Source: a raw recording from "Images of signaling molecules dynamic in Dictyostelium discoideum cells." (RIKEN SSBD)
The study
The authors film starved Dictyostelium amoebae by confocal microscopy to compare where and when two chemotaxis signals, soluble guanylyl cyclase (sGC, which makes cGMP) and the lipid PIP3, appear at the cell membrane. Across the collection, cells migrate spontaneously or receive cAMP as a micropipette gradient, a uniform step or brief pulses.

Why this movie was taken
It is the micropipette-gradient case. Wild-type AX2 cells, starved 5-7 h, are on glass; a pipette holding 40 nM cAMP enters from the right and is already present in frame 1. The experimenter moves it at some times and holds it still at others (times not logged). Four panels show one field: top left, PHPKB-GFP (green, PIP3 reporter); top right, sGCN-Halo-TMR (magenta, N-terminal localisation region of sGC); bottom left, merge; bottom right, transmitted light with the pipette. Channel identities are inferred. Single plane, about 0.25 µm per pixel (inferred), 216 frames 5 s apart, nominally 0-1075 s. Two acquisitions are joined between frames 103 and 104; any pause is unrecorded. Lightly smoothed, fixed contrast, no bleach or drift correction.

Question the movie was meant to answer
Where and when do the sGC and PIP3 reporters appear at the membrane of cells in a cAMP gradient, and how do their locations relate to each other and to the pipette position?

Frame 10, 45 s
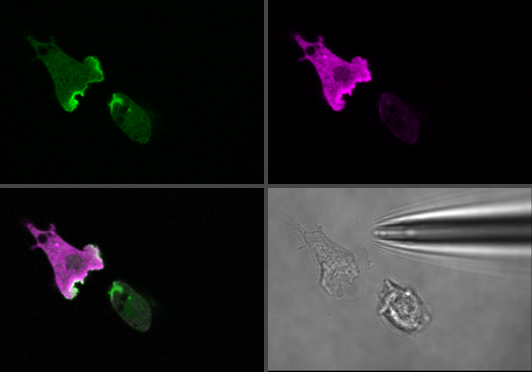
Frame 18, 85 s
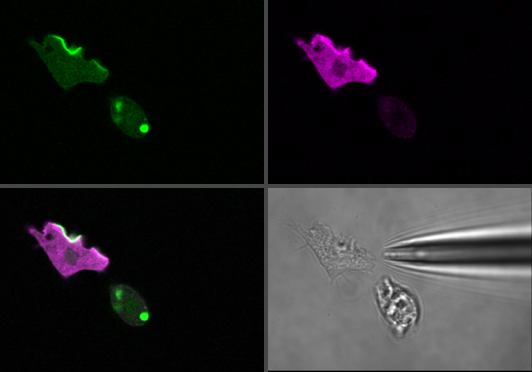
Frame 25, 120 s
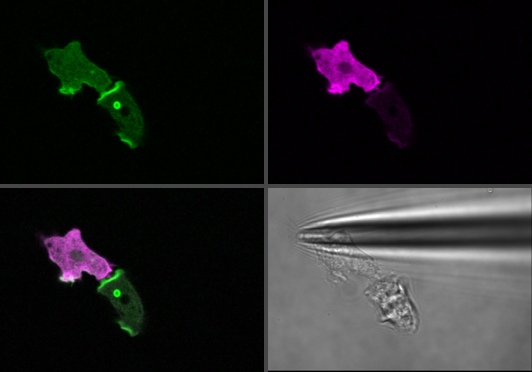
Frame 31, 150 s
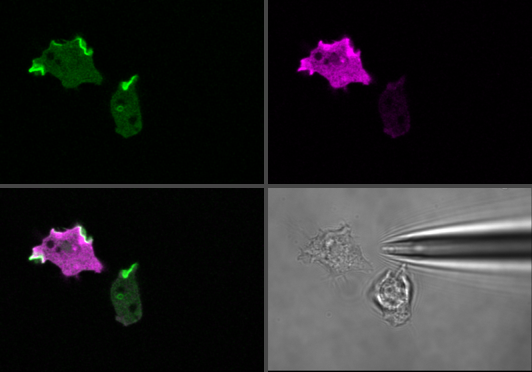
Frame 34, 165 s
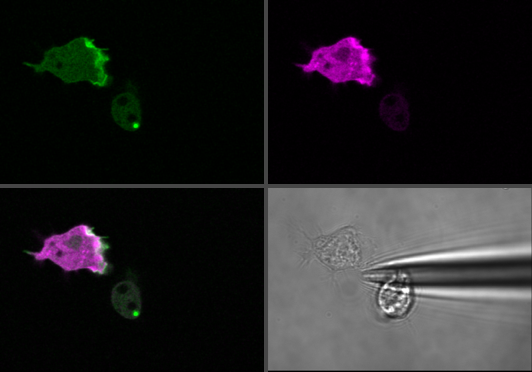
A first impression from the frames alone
Reorientation appears to change mode: overlapping fronts and short lags early, longer lags and sometimes a reporter-free gap late. Seen: at 35-60 s and 100-110 s the new PIP3 front forms while the old one is still lit. At 205-215 s the flank responds within about 5-10 s. Later, 690-695 s and about 925 s show almost no edge enrichment of either reporter before a new front appears, and source moves are followed by PIP3 only after about 20-25 s (725-750, 905-930, 985-1005 s). In between, the cell elongates into a stable axis while the pipette is nearly still. Inference: a matured polarity axis, stronger global inhibition or adaptation may require clearing before a new front nucleates. Source distance, local concentration and the missing pipette log are rival explanations, and there are few events.

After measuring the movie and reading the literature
Amoeba front-switching: no clear change of mode
In one amoeba following a moved attractant needle, the lit front follows the needle after roughly 15-20 seconds both early and late; fully dark intervals occur only later, but some occur without any turn, so a new mode of turning is not shown.

A Dictyostelium cell chasing a hand-moved cAMP pipette must dismantle one front and build another. The first reader proposed that this changes with time: overlapping, quick switches early; slow ones through a blank state late. I tracked the tip and mapped edge enrichment of both reporters around this one cell.

What speaks for a change comes first. Separate coexisting PIP3 patches occupy 18/55 early frames and 8/80 late ones. No early frame is fully dark, against about 15% later, and this is so whether or not the tip has just moved. Pooled lag is 14.7 s early and 19.3 s late; across nine analysis variants the excess is about one frame, excluding zero in three.

What speaks against a new mode is stronger. The reported contrast, 5-10 s against 20-25 s, is not found. By jump episode the early waits are, if anything, longer (medians 22.5-30 s, n=3-4, against 15-20 s, n=6-9; not significant). The fast early example is the end of a slower episode, because the tip had reached the upper side some 20 s before. The closest matched pair, jumps at 175-180 s and at 905 s, gives a new front after 20-30 s both times, with a near-dark edge (12% of its earlier value) early and a fully dark one late. This is one event against one.

Gaps do not belong to turning. PIP3 is absent at 300 s and repeatedly at 420-480 s with a nearly still pipette, while sGC remains enriched at 430-455 s. The 690-695 s gap belongs to a dim stretch that began after the tip was withdrawn to 11.7 um. Nor is elongation needed: the cell is compact at 915-925 s.

The simplest account is one response whose look depends on the manoeuvre. Large withdrawals were followed by near-extinction in 4 of 4 cases, smaller ones in 1 of 7; but all the large ones are late, so manoeuvre and time cannot be separated here. A decline in PIP3 amplitude is a live rival. Mechanism is untested: excitability, falling cAMP and matured polarity are inferences, the first two in line with published work.

These are lightly smoothed, contrast-scaled single-plane images, not projections. Scaling is fixed and signal stable, so it should not create the lags, but an out-of-plane front could mimic a gap. The decisive test, logged jumps of fixed size and distance in fresh and polarised cells with three-dimensional imaging, cannot be run here. The probable source paper could not be read.

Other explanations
1) Partial adaptation or declining PIP3 amplitude with time. For: 0/55 fully dark early frames, early term +3.7 in sqrt lit px, base rates in a check. Against: peak edge ratio recovers to about 6 at 790 and 905 s. About 20%; may coexist.
2) Matured polarity or inhibition requiring clearing before a new front. For: full gaps only after 270 s, more overlap early, a possible 5 s longer lag, longest axis (ratio about 4) at 675-710 s. Against: one early jump gives a near-gap and similar delay; gaps at 915-925 and 995-1000 s occur at axis ratio 1.4 and 1.9; gaps occur without a turn. About 15%.
3) Front outside the focal plane during gaps. Single-plane data cannot exclude it. About 5% as main cause.
4) Shared cAMP changes: the neighbour also goes dark at 920-945 s, but the two cells correlate weakly (rho 0.17) and the neighbour does not follow tip distance.

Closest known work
Nearest: PMC10933043 (opened, passages), a review: PIP3/Ras and sGC domains are parallel excitable systems biased by a gradient, with refractory periods of about 60 s and 10-20 s. Same: recurrent appearance and extinction. Differs: no pipette-jump lag or gap analysis in passages read.
PMC4272253 (opened, passages): front Ras activation is suppressed when cAMP falls, and polarity can persist without it. Could explain front loss on withdrawal; uses microfluidics and a Ras probe.
PMC3096608 (opened, passages): turning from the existing front in shallow gradients, new pseudopod in steep ones; model and pseudopods rather than these reporters.
PMC6432713 (opened, passages): excitable Ras drives PIP3; says gradients often give stationary PIP3 domains, whereas here they flicker.
PMC7465517, PMC3310873: seen in search only.
Left as new: only this cell's per-manoeuvre description.

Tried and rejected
Per-frame waiting times looked longer late, which goes against my reading, but consecutive frames are not independent and three early waits (230-245 s at 180-190 s) are false because the tip moved on; merged episodes replaced them. Tip distance as sole cause was rejected: some gaps occur at 1-4 um, and distance, elongation and epoch together explain 37% of variance with an early effect left. Lit area correlates with tip distance 10 s earlier at only rho -0.31, with autocorrelated samples. The first lag measure dropped dark frames; keeping them gives 14.7 vs 20.0 s, with 2 of 3 block lengths excluding zero. The middle stretch cannot give a lag because the bearing barely changes.

